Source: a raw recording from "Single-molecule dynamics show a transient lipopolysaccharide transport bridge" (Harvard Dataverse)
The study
The authors image bacteria (inferred to be live Escherichia coli) by TIRF microscopy, which lights only the side of each cell next to the coverslip. One subunit of the machine (LptA, B, C, D or E) is dye-labelled per recording. By general knowledge, these proteins carry LPS from the inner to the outer membrane. The collection has fast recordings for tracking and slower ones for spot lifetimes, with several treatments and controls.

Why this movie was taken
It is one of many lifetime recordings, here of untreated cells. Grey shows labelled LptC, the inner-membrane-anchored subunit (tag and exact dye unknown). Single panel; no cell outlines, no stimulus recorded. 150 frames, 0.50 s apart, 0 to 74.8 s, from the start of a 200 s recording; exposure unknown. The crop is 30.7 µm wide (0.080 µm per pixel), chosen because it is spot-rich, smoothed, background-subtracted, at one fixed contrast; the brightest objects saturate. No bleach or drift correction. Spots can also vanish by bleaching, blinking or leaving the lit zone; some may be dye stuck to the glass. Brightness and spot counts cannot be compared between movies.

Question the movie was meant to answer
How long do individual LptC spots stay visible in one place, and do they move, appear or disappear over time?

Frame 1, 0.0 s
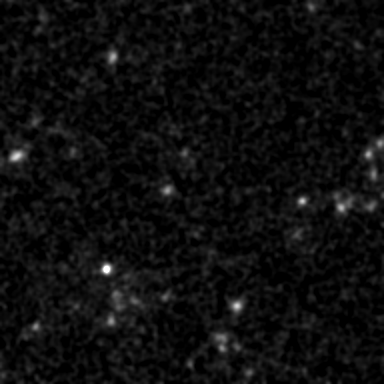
LptC is held in the inner membrane of these cells by a single helix, with its folded domain in the periplasm. From other work, it associates with LptB2FG, the ATP-driven pump that extracts LPS from the inner membrane, and passes LPS to LptA. LptA links LptC to LptD/E in the outer membrane, forming a bridge along which each ATP-powered step pushes LPS toward the cell surface. An LptC outside a bridge should diffuse in the inner membrane, whereas one docked in a bridge should be tethered to the barely mobile LptD. The time a spot stays in place could therefore report how long a bridge lasts, within the limits set by bleaching and blinking.

At the start, labelled LptC is already concentrated in about a dozen compact, diffraction-sized spots, some isolated and some in small groups that may share a cell, though no outlines confirm this. These are candidates for confined molecules. Fainter, smeared patches, such as those beside the brightest spot, could be LptC moving during the exposure or lying deeper in the evanescent field. The brightest spot could hold several dyes or be stuck to the glass. One frame cannot separate bound from mobile LptC; the following frames must show which spots persist.

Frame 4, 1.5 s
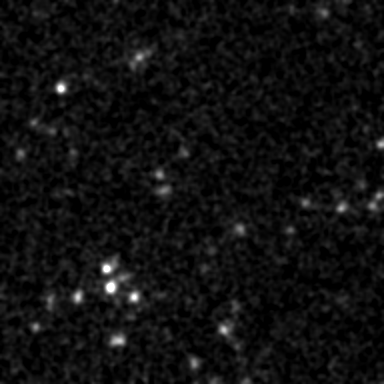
LptC is switching between visible, confined states and dim or undetected ones within about a second. New compact spots arise near the persistent brightest spot: one is sharp by 1.0 s and holds its place to 1.5 s, about 1.5 µm away, and a neighbour sharpens over the same two frames. An isolated spot far from them does likewise. This fits mobile LptC, blurred while diffusing, being captured by a bridge partway through an exposure, though a dye recovering from a dark state would look similar.

Loss is just as quick. One spot stays put through 1.0 s, then has almost gone by 1.5 s; another lasts only to 0.5 s. Release, bleaching or blinking could each explain this. Other spots stay in place throughout, including the brightest, which could be stably docked LptC or dye stuck to the glass. Faint streaks beside the new spots are probably mobile LptC. The dwell times already differ, but 1.5 s is too short to measure the longer ones.

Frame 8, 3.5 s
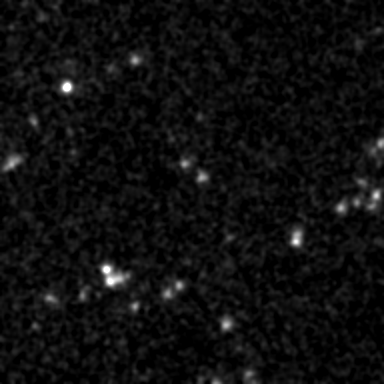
LptC is switching between confinement and movement, with confined dwells ranging from about a second to longer than the record so far. At the far left, a faint patch condenses into a compact spot at 2.5 and 3.0 s, then smears and shifts at 3.5 s. Because it stays visible, regained mobility explains this better than bleaching, as expected if LptC briefly joined a bridge and left, though weaker membrane trapping would look similar. Conversely, a patch in the right half is diffuse at 3.0 s and tighter at 3.5 s, suggesting LptC being captured.

The brightest LptC from the first frame keeps its place to within about 0.1 µm, so a docked molecule and dye stuck to the glass both remain possible. The movement is in its close neighbour, now equally bright, which steps about 0.3 µm toward it by 2.0 s, nearly holds to 3.0 s and trails a smear to one side at 3.5 s. Because only one of the pair moves, this is not stage drift; a loosely trapped LptC fits. An isolated bright spot creeps about 0.5 µm while remaining compact, so compactness alone does not prove docking to LptD. Other spots vanish within 0.5–1 s, for reasons still unresolved.

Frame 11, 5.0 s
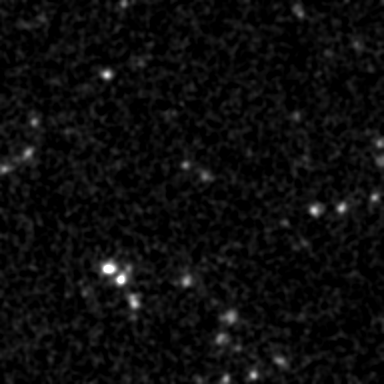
LptC keeps exchanging between mobile and confined states. In the lower middle, two neighbouring spots give way to one drifting, diffuse patch by 4.5 s, which tightens to a compact spot at 5.0 s, probably a mobile LptC being held. By contrast, one spot in the right-hand group stays put for the full 1.5 s, as a tethered bridge should.

In the brightest pair, one spot holds and widens, perhaps because a second LptC joins it; its neighbour shifts about 0.8 µm by 4.0 s, then stays. That is about as far as a single-helix inner-membrane protein in E. coli should diffuse in half a second (0.2–0.4 µm²/s in other work [PMC4276291]), and the smear already reaching that way at 3.5 s favours movement, though replacement is possible. The isolated bright spot fades by 4.0 s. Another arises over 3 µm away, too far for such diffusion in half a second, so likely a different molecule.

The two central spots dim, one becoming undetectable at 4.5 s, then both reappear in nearly the same places. Blinking is the simplest cause, so some apparent losses are not releases.

The far-left smear at 3.5 s resolves into two separating spots, so it may have been overlapping molecules rather than one regaining mobility.

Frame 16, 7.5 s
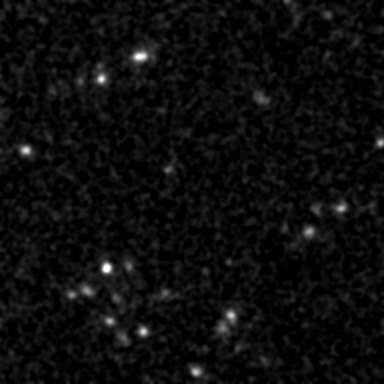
LptC keeps exchanging between long confinement and brief visits. The brightest LptC spot, one in the right-hand group and one at the far-right edge hold their places for the whole 2.5 s, the best candidates so far for bridge-docked LptC. The brightest also narrows again, and at 7.0 s it has a short tail that is gone at 7.5 s, which supports the idea that a second LptC overlaps it only briefly. Its close neighbour smears at 5.5 s and is undetectable by 6.0 s.

In the lower middle, two LptC spots become one brighter spot at 6.0 and 6.5 s, stretch at 7.0 s, then appear as two again. Two molecules probably came within the diffraction limit and parted; this does not show that they bound each other. At upper left, an elongated patch tightens and brightens by 7.0 s, suggesting capture, and a smear in the right-hand group similarly condenses by 7.5 s.

The far-left spot disappears at 6.5 s and returns about 0.7 µm away, so blinking or replacement could again split or join apparent dwells.

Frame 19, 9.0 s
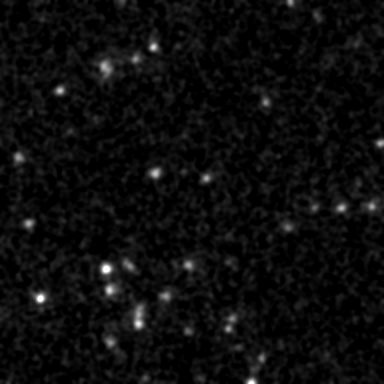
LptC shows both stable confinement and what looks like release. In the lower middle, one LptC spot holds its place at 8.0 and 8.5 s; at 9.0 s a streak runs from that site to a compact spot about 1.3 µm away. Because signal links the two places, LptC moving along the inner membrane and then slowing explains this better than bleaching, as expected if a bridge came apart, though a second molecule could add the streak.

To the left of the brightest spot, a new spot appears at full sharpness at 8.0 s and stays within about 0.1 µm to 9.0 s. The nearest earlier spots are still visible at 8.0 s, so this is probably a different LptC, newly captured or recovering from a dark state.

The brightest LptC and one in the right-hand group remain fixed, strengthening them as docked candidates. The upper-left patch fades at 8.0 s and is missing at 8.5 s, but weaker signal returns within about 0.4 µm at 9.0 s, so either the capture was brief or a held LptC blinked.

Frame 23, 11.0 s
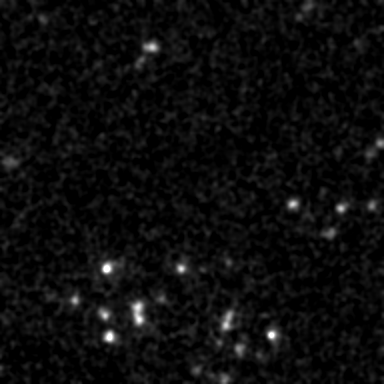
LptC keeps cycling through short dwells around a few fixed sites. The brightest LptC spot and the fixed one in the right-hand group have not moved. A second LptC appears against the brightest spot at 9.5 s, resolves about 1 µm away at 10.0 s, closes in at 10.5 s and is gone at 11.0 s, so mobile LptC can pass close to a held one without staying.

In the right-hand group, a faint smear at 10.5 s becomes a sharp spot at 11.0 s, as expected for capture. The LptC left of the brightest spot holds until 10.0 s, then vanishes with no trail, which fits bleaching or blinking at least as well as release. Both central spots are also lost by 10.0 s and have not returned.

In the lower middle, two spots 1 to 1.4 µm apart stand at 10.0, 10.5 and 11.0 s, so the streak at 9.0 s may have been two LptC molecules rather than one released from a bridge.

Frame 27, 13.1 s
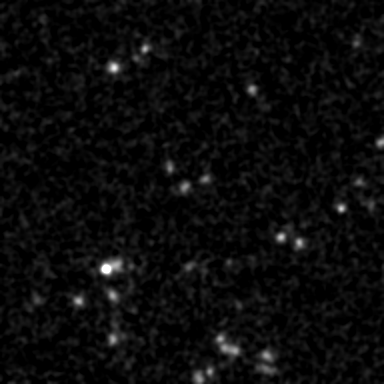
LptC goes on trading confinement for mobility, and one central molecule gives a fairly clear release candidate. Level with the brightest spot, an LptC stays compact at 11.0 and 11.5 s, grows a tail at 12.0 s, then remains as a faint blur roughly half a micrometre away. Bleaching would leave no such trace, so probably it left a bridge or a weaker trap, though a second dim molecule could mimic this.

The reverse occurs at upper left, where an elongated patch at 12.6 s tightens into a sharp spot by 13.1 s. Three spots also emerge in the previously dark centre, probably newly slowed or recovering LptC.

The spot that condensed in the right-hand group at 11.0 s holds until 12.0 s, then vanishes; a spot below it was already faintly visible, so this is not one molecule hopping. A lower-left spot dims and returns twice at nearly the same site, favouring blinking. The brightest LptC and the fixed right-hand one still have not moved.

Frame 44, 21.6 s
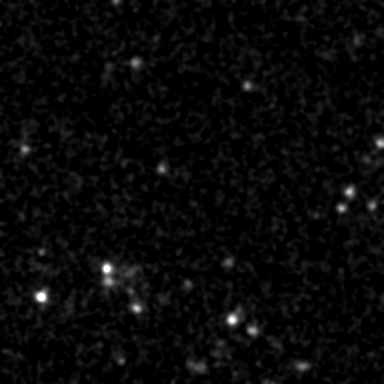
LptC turnover continues around a few lasting sites. The brightest LptC and the fixed right-hand one keep their places throughout, over 21 s by now, and so does the far-right edge spot, present since the start. These fit LptC docked in long-lived bridges, although stuck dye, or replacement at the same site, could look similar. If the right-hand spot is one dye, bleaching need not end a dwell within a second or two, so many brief dwells are probably movement or blinking.

Around the brightest LptC, the second spot merges at 16.1 s, separates by about 1 µm at 17.1 s, and other spots crowd nearby before thinning out by 18.6 s. These are probably mobile molecules, perhaps in the same cell, slowing only briefly.

In the upper right half, the isolated LptC disappears by 14.6 s; a faint blur at 17.1 s becomes a sharp spot nearby at 18.6 s and stays to 21.6 s. The blur favours capture of a mobile molecule over simple dye recovery. The upper-left LptC that tightened at 13.1 s is diffuse by 14.6 s, so that capture was short.

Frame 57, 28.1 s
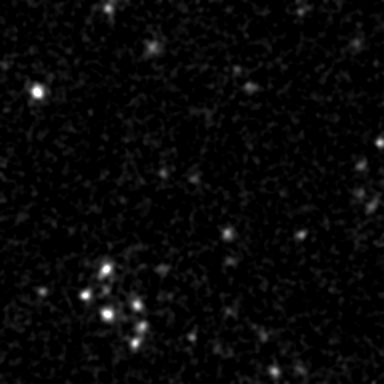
LptC is ending some long dwells and starting others. The right-hand LptC noted as fixed keeps its place at steady brightness until 25.6 s, is missing at 26.1 s and has not returned. It was there from the first frame, so that dwell lasted at least 25 s. The loss takes a single step with no trail, as one dye bleaching or one bridge coming apart would. The brightest LptC and the far-right one remain. The LptC that sharpened at 18.6 s holds until 27.1 s, then widens and shifts slightly.

Beneath the brightest LptC, a neighbour stays about 1.5 µm away from 22.1 to 27.6 s, so LptC around that site is not always passing through. At 28.1 s its site is nearly empty while two bright spots stand about 2 µm from it, by movement or replacement. This crowd spans some 6 µm, so probably more than one cell.

At upper left, an LptC spot is already sharp at 24.6 s, dims at 25.1 s, is missing at 25.6 s, and is bright again from 27.1 to 28.1 s within about 0.3 µm of its first place. Blinking or reuse of a local trap explains this better than one steady capture.

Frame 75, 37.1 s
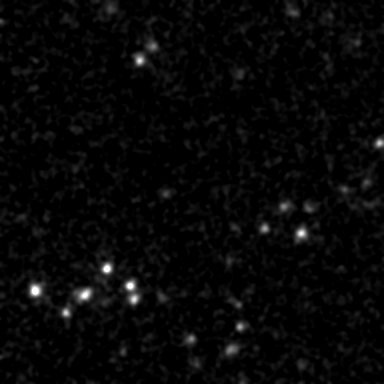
LptC keeps returning to a few lasting sites while the molecules around them turn over. The brightest LptC overlaps a neighbour at 31.1 s and touches one about 1 µm away at 34.1 s; by 35.6 s it is alone and compact at its original position. Such brief visits fit mobile LptC passing a tethered one. The far-right LptC also remains fixed, so both dwells now reach about 37 s, although stuck dye remains possible. A dimmer site in the right-hand group, occupied since the start with gaps of only 0.5–1 s, becomes mostly dark after about 35 s; its gaps fit one blinking dye or a reused site, and show how blinking can cut one dwell into several.

Below and left of the brightest spot, an LptC holds within about 0.1 µm from 32.6 to 37.1 s, brightening on the way, a new docking candidate. The upper-left LptC dims, recovers, creeps about 1 µm by 35.6 s and is lost by 37.1 s, so if it is one molecule, it was not rigidly docked, and its earlier brightening was not lasting capture.

Four spots populate the right half at 37.1 s. Two lie near positions occupied earlier and then dark, suggesting blinking or reuse of local trapping sites.

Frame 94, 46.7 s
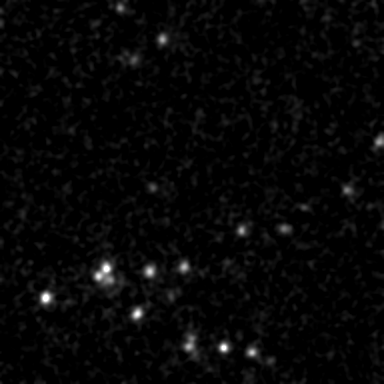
LptC now falls into two classes: a few near-immobile sites, and a larger pool that rarely keeps a place for more than a few seconds. The brightest LptC and the far-right one have each held their sites for about 47 s, fitting long-lived bridges, though stuck dye, several dyes or replacement in place could look the same. Another settles at the top edge at about 43 s and is still there, a new docking candidate. Neighbours around the brightest change repeatedly; two lie about 1 µm away at 46.7 s.

The docking candidate at lower left now looks wrong as a rigid bridge: it shifts about 0.7 µm between 38.2 and 39.2 s, holds the new place for 3.5 s, moves part of the way back and is gone by 45.7 s, more like LptC hopping between traps. Of the four right-half LptC spots, only the brightest clearly lasts to 40.2 s; its site is dark from 41.2 to 42.2 s, then occupied again within about 0.2 µm at 43.2 s, so blinking or a reused trap fits as well as a new molecule.

At upper left, LptC reappears several times within about 0.4 µm, last from 44.7 to 45.7 s, and at 45.2 s a second bright spot stands about 2.6 µm away for one frame. Repeated capture at a local trap, or a loosely attached cell, could explain this.

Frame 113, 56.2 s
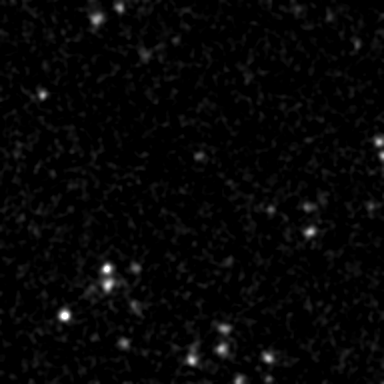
The LptC population remains split, with a few tethered sites surrounded by molecules that seldom settle. The brightest LptC and the far-right one have now kept their positions for about 56 s, and the top-edge one holds its place throughout this interval, about 13 s in all, although stuck dye still fits all three.

LptC next to the brightest one takes up different positions 1 to 1.7 µm away, and at 54.7 s the bright spot briefly elongates as if another molecule overlaps it. This is probably LptC roaming the same membrane, or a succession of molecules. Just to their right, three compact LptC spots at 46.7 s give way to faint smears by 48.2 s, suggesting regained mobility more than bleaching alone.

In the right half, LptC alternates between confinement and smearing: a compact spot stands there at 50.7, 52.7, 55.2 and 56.2 s, each time within about 0.8 µm, with smears or near-darkness between. Repeated brief trapping of mobile LptC fits this, though blinking could supply the dark gaps. At far left, LptC fades and returns within about 0.6 µm, favouring blinking or a local trap over a one-off visitor.

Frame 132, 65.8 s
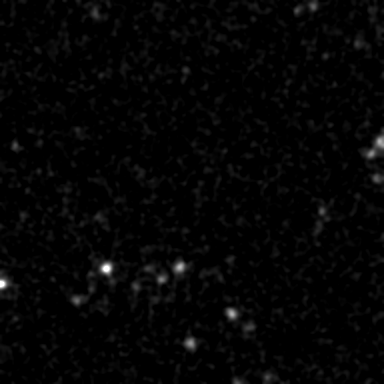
LptC has lost one tethered candidate and gained another lasting spot while most molecules stay transient. The top-edge LptC holds its place at steady brightness until 63.3 s and is gone at 63.8 s, ending a dwell of about 20 s in one step. The diffuse LptC beside it was already present at 62.8 s, so it is no proof of release, and bleaching fits equally well. A left-edge spot appears at full sharpness at 58.7 s and stays put to 65.8 s; it is more than twice as bright as the top-edge one was, so several dyes, or dye landing on the glass, fit at least as well as one LptC being captured. The brightest (about 65 s) and far-right ones remain; such persistence makes several dyes, replacement or stuck dye harder to dismiss for the brightest.

Near the centre, LptC is sharp at 59.2 s, dims in place, then is blurred about 0.9 µm away at 61.2 s, a possible release. The upper-left LptC shifts about 1 µm while compact before vanishing, arguing against rigid docking. Neighbours of the brightest dim at 62.8 s, crowd back at 64.3 s and largely disperse by 65.8 s, probably mobile LptC slowing briefly or dyes blinking.

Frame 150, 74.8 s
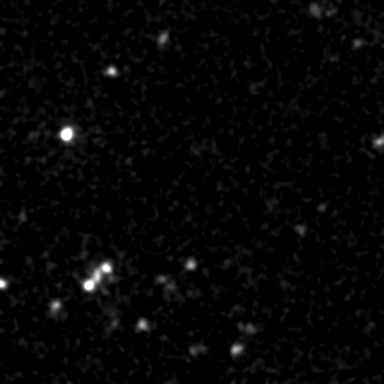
LptC remains divided between a few lasting sites and a quickly renewing pool as this excerpt ends. The brightest LptC and the far-right one have both held their places for the whole 75 s, so bleaching has set no shorter limit there. The far-right one shows no downward step in brightness, which argues against a cluster of dyes bleaching one by one. Long-lived bridges fit, but replacement or stuck dye remain possible. The left-edge spot is undetectable at 72.8 and 73.3 s and back in place at 73.8 s, favouring blinking over release.

At upper left, a very bright spot appears sharp at 69.3 s and stays put, fading almost to nothing at 72.8 s and recovering fully by 73.8 s. This suggests blinking dye, perhaps several dyes or dye landed on the glass, rather than one LptC being captured.

Beside the brightest LptC, a spot about 1.9 µm away at 68.8 s is missing from that site at 70.3 s, and one returns nearly there at 74.8 s, joined to it by intermediate signal. Mobile molecules revisiting a local trap, or blinking, could explain this, so visible dwell times alone cannot give bridge lifetimes.

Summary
From other work, LptC sits in the inner membrane, takes LPS from the ATP-driven LptB2FG pump and passes it to LptA, whose bridge to LptD/E carries LPS outward. Free LptC should diffuse, and bridge-docked LptC should stay put.

Over 75 s, LptC showed both behaviours. Most spots appeared, sharpened, blurred or vanished within a second or two; only about one appearance in nine lasted 2 s. One tightened at upper left at 13.1 s, and one gained a tail and blurred at 12.0 s, probably capture and release. A few sites lasted. One right-hand LptC stayed at least 25 s and a top-edge one about 20 s, each lost in a single step. The brightest and far-right sites were occupied in every frame, the brightest within about 0.1 µm of its starting place.

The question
Partly answered. LptC spots do appear, disappear and move. Visible dwells range from about 0.5 s to at least the 75 s recorded, with about 10, 20 and 25 s between. The 0.0, 7.5, 13.1, 46.7 and 74.8 s frames show the brightest and far-right sites keeping their positions while most others change; 11.0–13.1 s shows the clearest apparent capture and release.

Bridge lifetime is not answered. Spots returning in place, as at the left edge from 73.3 to 73.8 s, suggest blinking, and most losses leave no trail. In two sister recordings with longer frame intervals, about a quarter of spots reached the next frame, against about 40% here, so elapsed time as well as light exposure probably ends short visits, as movement would. The longest dwells are the least safe: in a sister recording with cell outlines, five of the ten spots lasting 10 s or more lay outside the cells, against about 3% of those under 5 s. Stuck dye is therefore a serious explanation for the longest dwells here. Crowding makes many identities uncertain.

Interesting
LptC repeatedly gathered within 2 µm of the brightest site (13.1, 46.7, 74.8 s). This could mark a membrane region rich in bridges, or simply a well-lit cell, and the brightest spot itself, about twice as bright as the fixed right-hand one, may hold several dyes or be stuck. Confidence is low to moderate. Cell outlines and two-colour imaging with LptD would test it.

LptC spots kept appearing to 74.8 s, although their number fell by about a third and the diffuse haze fell further. Bleaching probably drains the pool while mobile LptC enters from the unlit membrane, though dark dyes recovering would look similar to that supply. I am fairly sure of the partial persistence, not of its cause. Bleaching the lit face and measuring recovery, alongside fixed cells, would separate these.

Some LptC crept while compact: about 0.5 µm by 3.5 s, and about 1 µm before 36 s and again before 61 s, all in one small area at upper left. This might be LptC on LptB2FG without a complete bridge, moving slowly, but the shared place makes a loosely attached cell at least as likely. Confidence is low. Faster tracking with labelled LptB2FG, with and without LptA or LptD depletion, would test it.

